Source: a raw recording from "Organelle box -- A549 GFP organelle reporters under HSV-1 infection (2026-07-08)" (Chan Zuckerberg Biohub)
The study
Live human lung adenocarcinoma A549 cells, each well carrying one GFP-tagged organelle marker, were left uninfected or infected with mCherry-tagged herpes simplex virus 1 at MOI 3, and imaged on a spinning-disk confocal.

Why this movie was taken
It is one uninfected control field (well A5) from a systematic collection, not chosen for what it shows; this marker was filmed in 14 control and 21 infected fields. Top left: GFP-tagged ATP1B3, a plasma membrane marker, as a maximum projection that may not span the cells' whole depth. Top right: label-free phase, one plane. Bottom left: the virus's mCherry channel, one plane; no virus was added to this well. Bottom right: Hoechst (DNA), one plane. There are 7 frames, at 0, 3, 6, 9, 12, 15 and 18 h after virus was added to the infected wells; 0.351 µm per pixel. Fluorescence is reduced in size and shown at gamma 0.7 with fixed contrast, so the brightest parts can saturate; bleaching, drift and focus are not corrected. Cells can move, divide or detach unseen between frames. Fields of one well may overlap and are not independent replicates.

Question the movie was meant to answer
Without virus, what do the cells, their nuclei and the ATP1B3 signal look like over 18 h, and what, if anything, changes?

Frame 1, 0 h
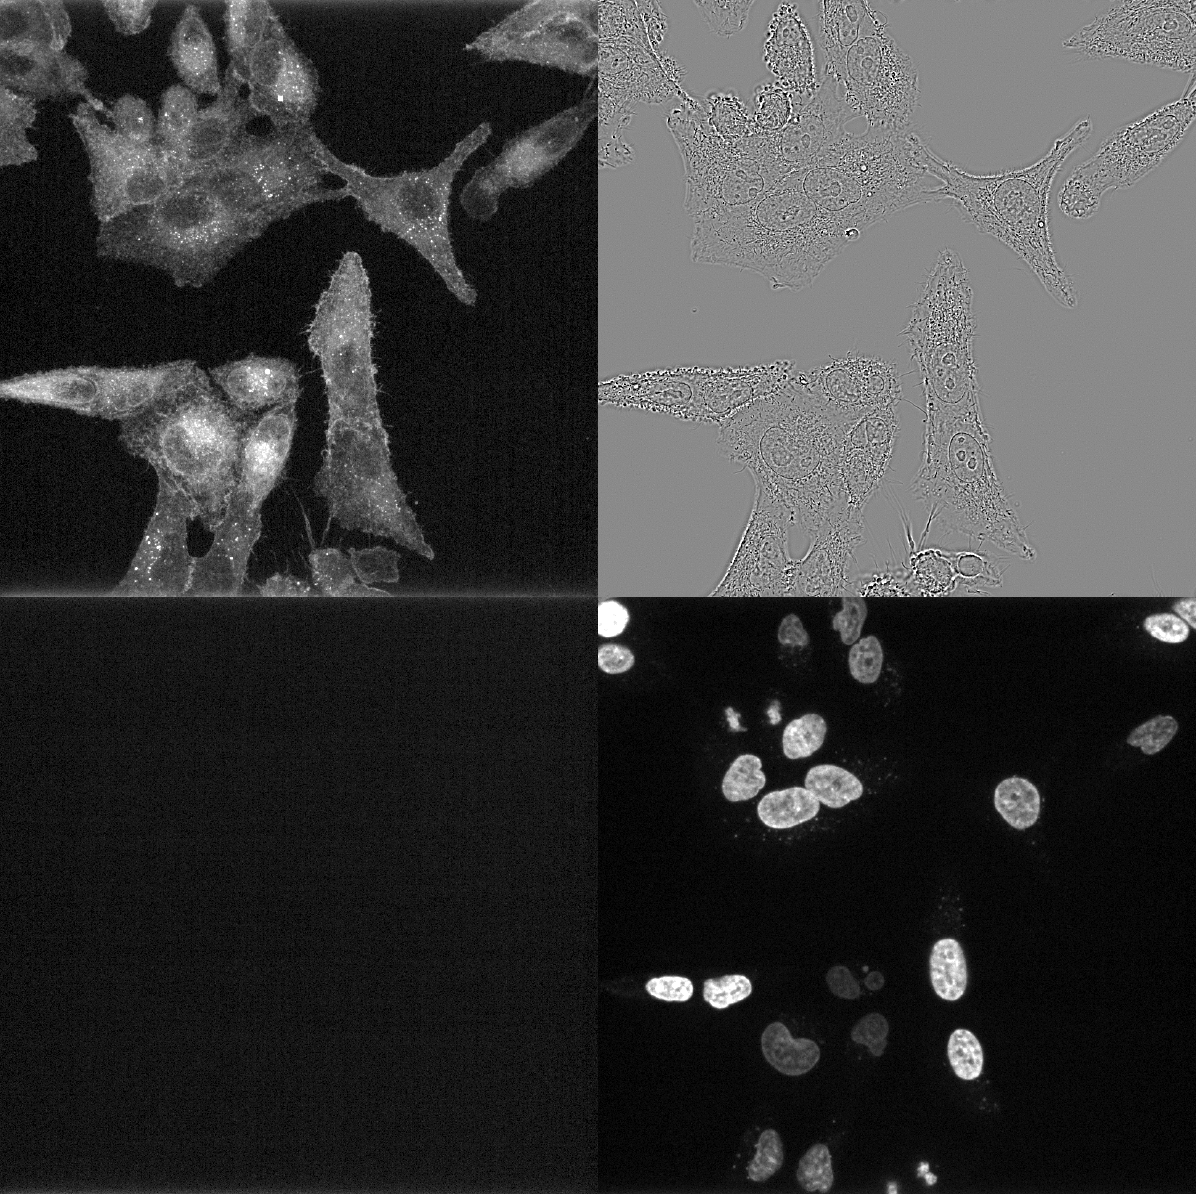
These A549 lung carcinoma cells carry a GFP tag on ATP1B3, the β3 subunit of the Na⁺/K⁺-ATPase. From other work, β subunits pair with the catalytic α subunit in the ER, and only assembled complexes go on through the Golgi to the surface (PMC8192048), where the pump exports three Na⁺ for every two K⁺ imported; some is later endocytosed and recycled or degraded. With no virus added, this well shows what growth, division and repeated imaging do on their own over 18 h, the baseline for judging HSV-1 effects.

At 0 h the cells are spread in small islands with open space around them. ATP1B3 outlines cell edges, contacts and fine filopodia-like protrusions, but also fills a perinuclear haze, faint nuclear rims and bright puncta, probably ER, Golgi and endosomes or lysosomes. In the lower island it is already one-sided: in the large cell the brightest pool sits in the hollow of a kidney-shaped nucleus, as a Golgi or recycling centre would. Signal overlying the cell bodies also includes surface membrane, since this is a projection.

The population is cycling: two small rounded neighbours in the upper island each hold a compact chromatin mass, consistent with late mitosis, and a similar pair lies at the lower edge. Most other nuclei are smooth interphase ovals with nucleoli. One lower-island cell has a separate round DNA body about 7 µm across, roughly half its nucleus's width and so large for a micronucleus, plus a smaller speck; an earlier segregation error is one possible origin. The mCherry channel shows no viral signal.

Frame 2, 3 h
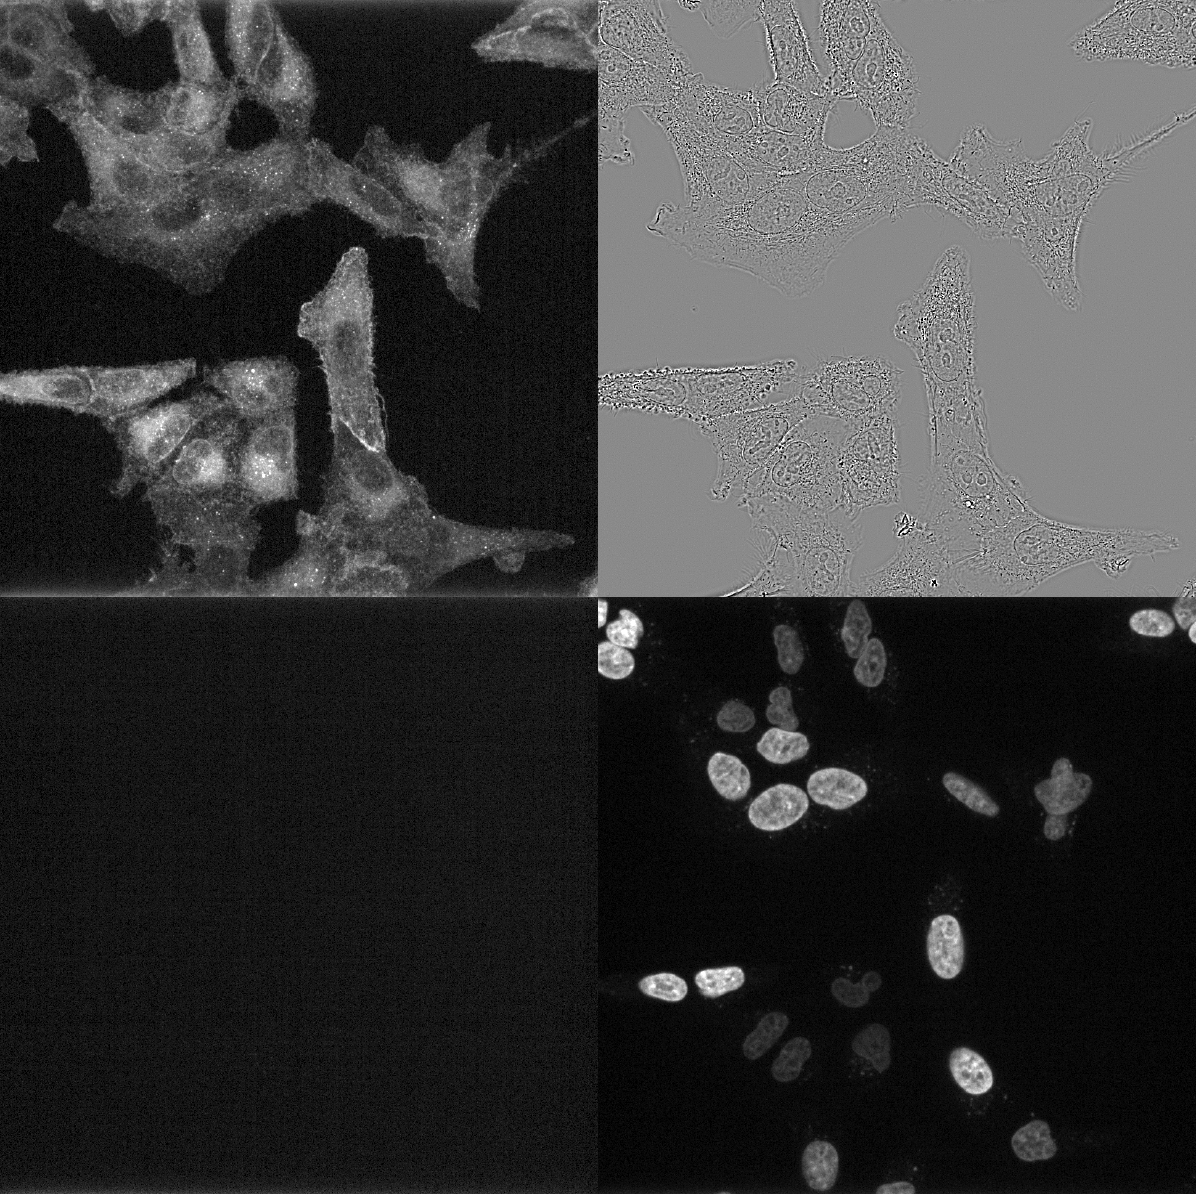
The uninfected cells keep dividing and moving, and the paired compact chromatin masses seen at 0 h in the upper island are best explained as daughters leaving mitosis. Both cells there have flattened back among their neighbours, and their chromatin has decondensed into two dim interphase nuclei, one lobed. The rounded pair at the lower edge has also gone; a spread cell with a notched nucleus, probably one of those daughters, now lies beside it, and a second nucleus sits at the edge.

Two more cells probably divided between frames. In the lower island, the cell with the kidney-shaped nucleus (about 320 µm²) is replaced by two cells with parallel nuclei about half that area and ATP1B3 along the border between them; each daughter already has its own one-sided juxtanuclear ATP1B3 pool, so that compartment was shared out or rebuilt within 3 h. In the right-hand group, two cells are now probably three. The separate cell has crawled into contact with the branched cell, leaving a thin tail, and the branched cell's large bright nucleus has given way to a slim one and, beside it, a cross-shaped outline that fits two overlapping nuclei.

ATP1B3 now marks a sharp line where the two elongated cells meet, probably stacked or overlapping membrane rather than new protein. The extra DNA body now abuts its nucleus, and that cell is surviving. The mCherry channel stays empty.

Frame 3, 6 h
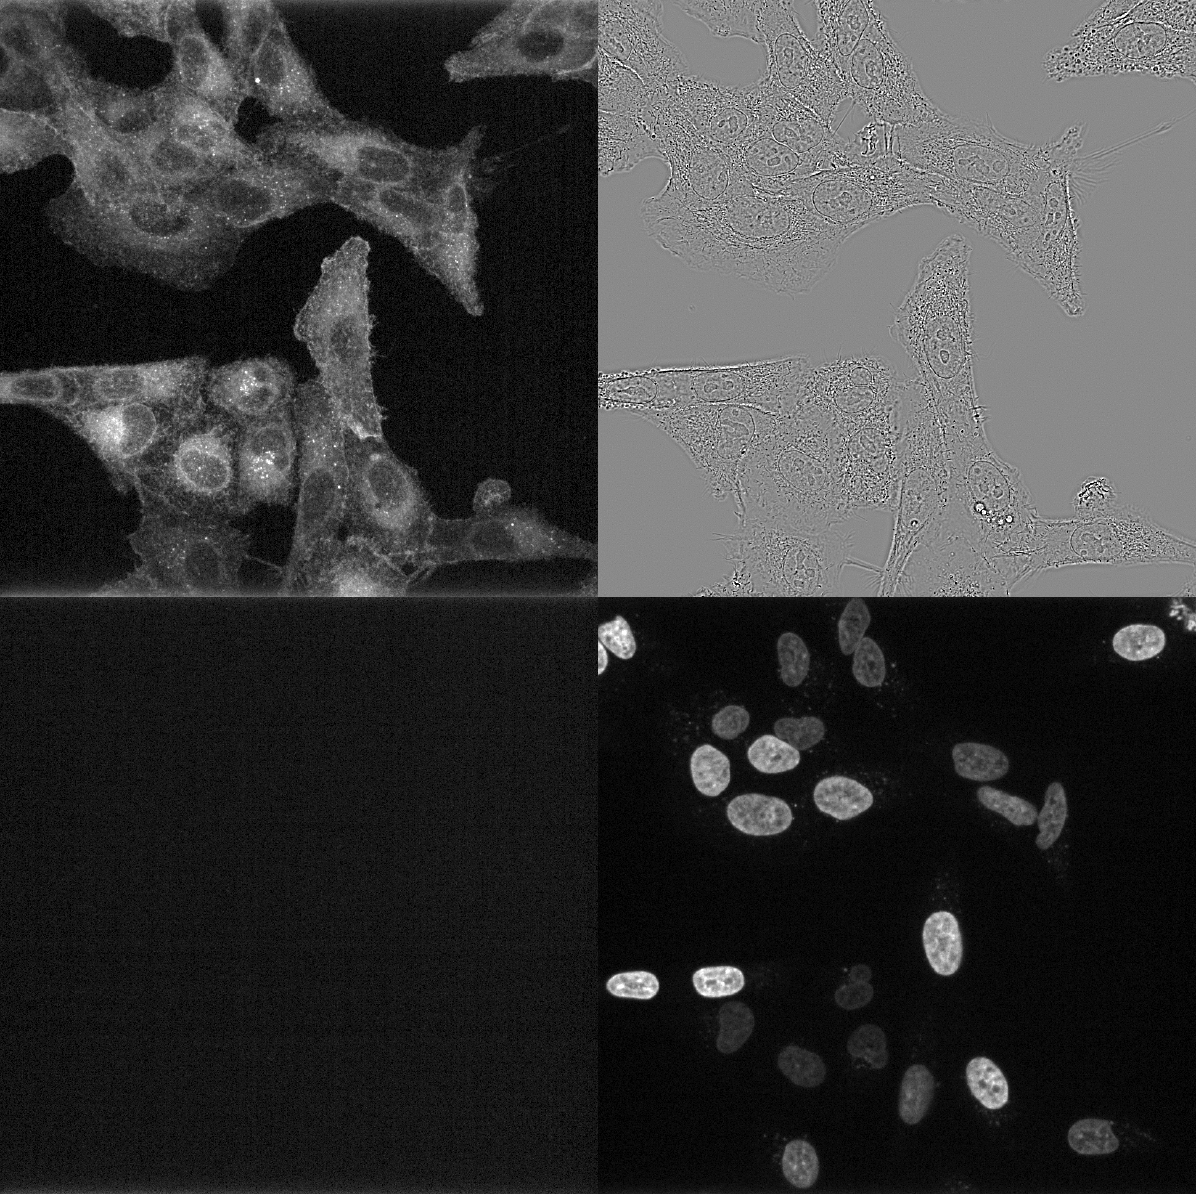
The uninfected cells spend this interval mainly moving and rearranging contacts. An elongated cell has crawled in from the lower edge, its oval nucleus advancing about 30 µm, roughly 10 µm per hour; it could be one of the 0 h lower-edge daughters, and it now fills the gap between the small island and the elongated cells. In the right-hand group the long tail has withdrawn, leaving only thin, faint fibres. Three separate oval nuclei now lie there where there were two at 0 h. This supports a division of the branched cell before 3 h: two of the nuclei lie where it stood and hold about a third to two fifths of its Hoechst each, while the third keeps the bright juxtanuclear ATP1B3 of the cell that migrated in.

The probable lower-island daughters have moved apart and their nuclei are larger and rounder, fitting growth through interphase. ATP1B3 now rings one daughter's nucleus while staying brighter on one side, and sits on one side of the other's; two neighbours hold clustered bright puncta. This suggests pump subunits in ER, Golgi and endosomes or lysosomes, though focus could sharpen the rims. The ATP1B3 line between the elongated cells has shrunk to a short patch, supporting changing membrane overlap rather than a stable protein-rich junction.

At the field edge in the upper-right group one nucleus has become bright, broken clumps of chromatin, either an early mitosis or a dying cell. The mCherry channel remains empty.

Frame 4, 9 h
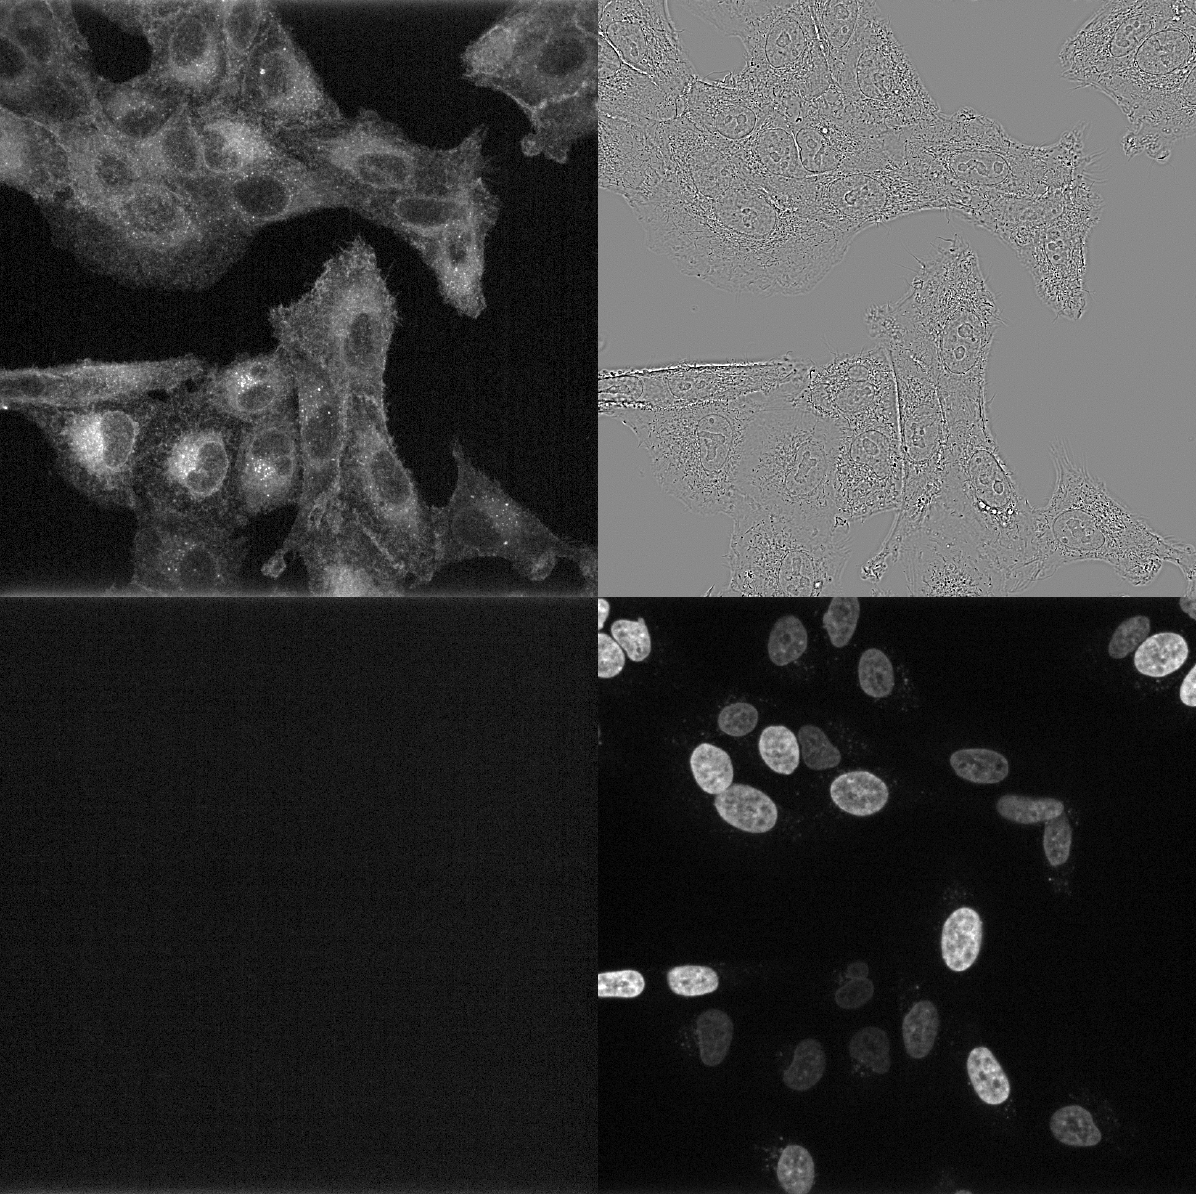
The uninfected cells spend this interval consolidating contacts and migrating. The small gap at the right of the upper island has closed as neighbouring cells spread into it, while a larger one at its upper margin stays open. In the middle group, the elongated cell has carried its nucleus about 23 µm up alongside its neighbour, trailing a thin process that ends in a knob. That neighbour now has a broader front fringed with fine protrusions. The small granular, anucleate body above the lower-right cell is gone from there, where the cell now sends out a pointed extension, but a similar one sits on its opposite margin; both are probably retracting or blebbing protrusions.

In the probable daughter whose nucleus was ringed, ATP1B3 is again concentrated on one side, against a nuclear indentation, as it was at 3 h. This suggests a juxtanuclear Golgi or recycling compartment that turns or rises relative to the nucleus, although a focus shift could contribute.

More nuclei have appeared in the upper-right group. The condensed, clumped chromatin at the field edge at 6 h may have been mitotic, but cells entering the field explain this equally well. No clear mitotic figure remains. The micronucleus-like body persists, and mCherry stays empty.

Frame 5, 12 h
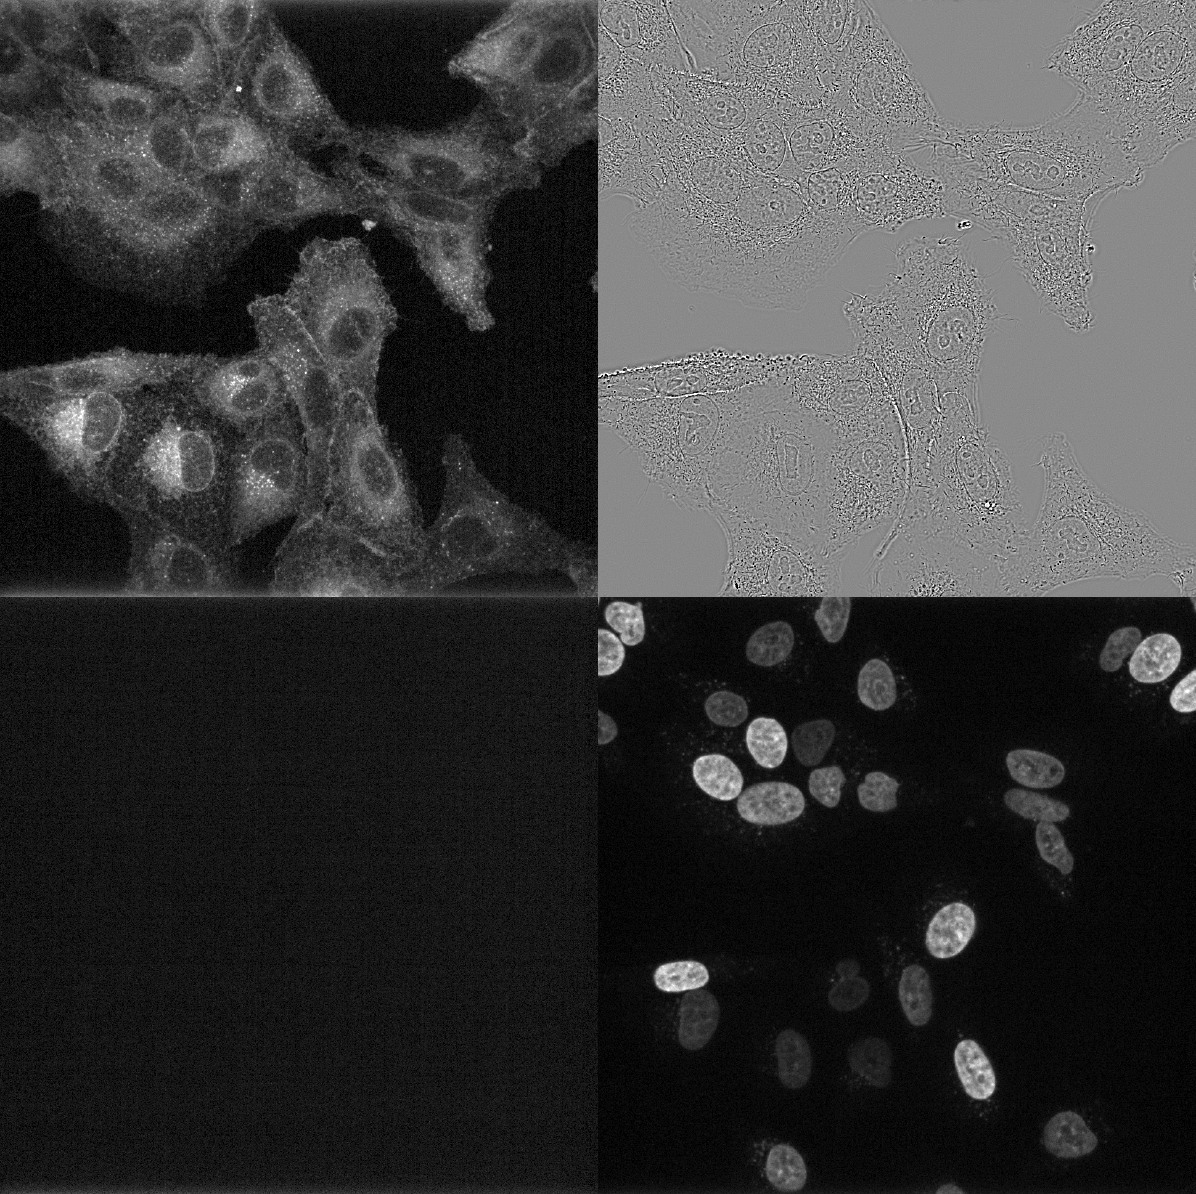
One upper-island cell has probably completed division within this interval. Its large, bright nucleus at 9 h (about 350 µm²) is replaced by two smaller, dimmer nuclei of about 205 µm² each with notched outlines, consistent with chromatin shared between daughters in early G1. Mitosis itself fell between frames, and single-plane Hoechst cannot measure DNA content. The nearby cell edge has drawn in, leaving a narrower bridge to the right-hand group. That group has spread toward the upper-right cells and now touches them, so motility is joining islands while loosening older contacts.

The middle elongated cell has moved its nucleus further up and lost the knob at its rear, but the thin process itself still runs down between its neighbours in the phase image, so the rear has only partly retracted. One of the two left-hand elongated cells has probably left the field.

In the two lower-island cells, ATP1B3 remains concentrated beside the nucleus and also marks a clear nuclear rim. Its persistence favours a real juxtanuclear Golgi or recycling pool, plus ER and nuclear envelope, over a passing focus shift. The micronucleus-like body persists, and mCherry stays empty.

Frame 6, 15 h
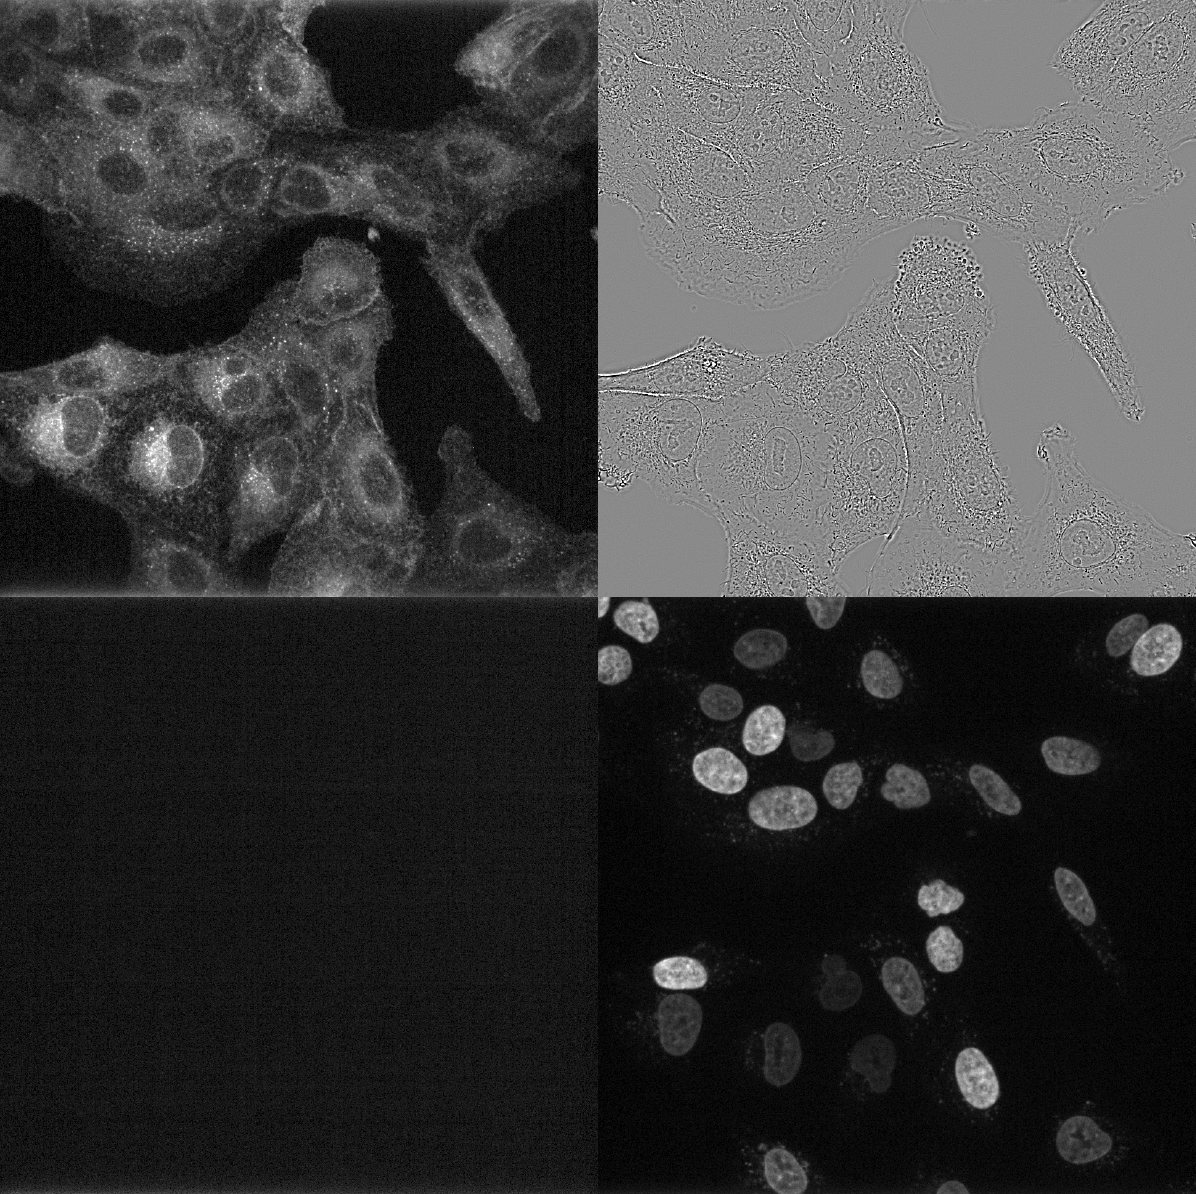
The cell at the top of the middle group has probably divided in this interval. Its single large, Hoechst-bright nucleus is replaced by two smaller, crumpled nuclei, and ATP1B3 marks a curved border between the two cell bodies. Bead-like bumps around the upper daughter's margin fit membrane blebbing as it respreads, though vesicles are possible. The lumpy chromatin suggests nuclei still re-forming in early G1. The probable daughters reported at 12 h have slightly fuller nuclei that remain notched, supporting recent mitotic exit.

The right-hand group has dispersed. Its three closely packed nuclei are now well apart: one cell has moved into the bridge to the upper island, thickening it, another has spread outward, and the third has stretched into a narrow spindle held by a thin neck. Motility is thus rebuilding the contact that weakened earlier.

In the lower-island cells, ATP1B3 keeps its juxtanuclear pool and nuclear rim. The micronucleus-like body persists, and mCherry stays empty.

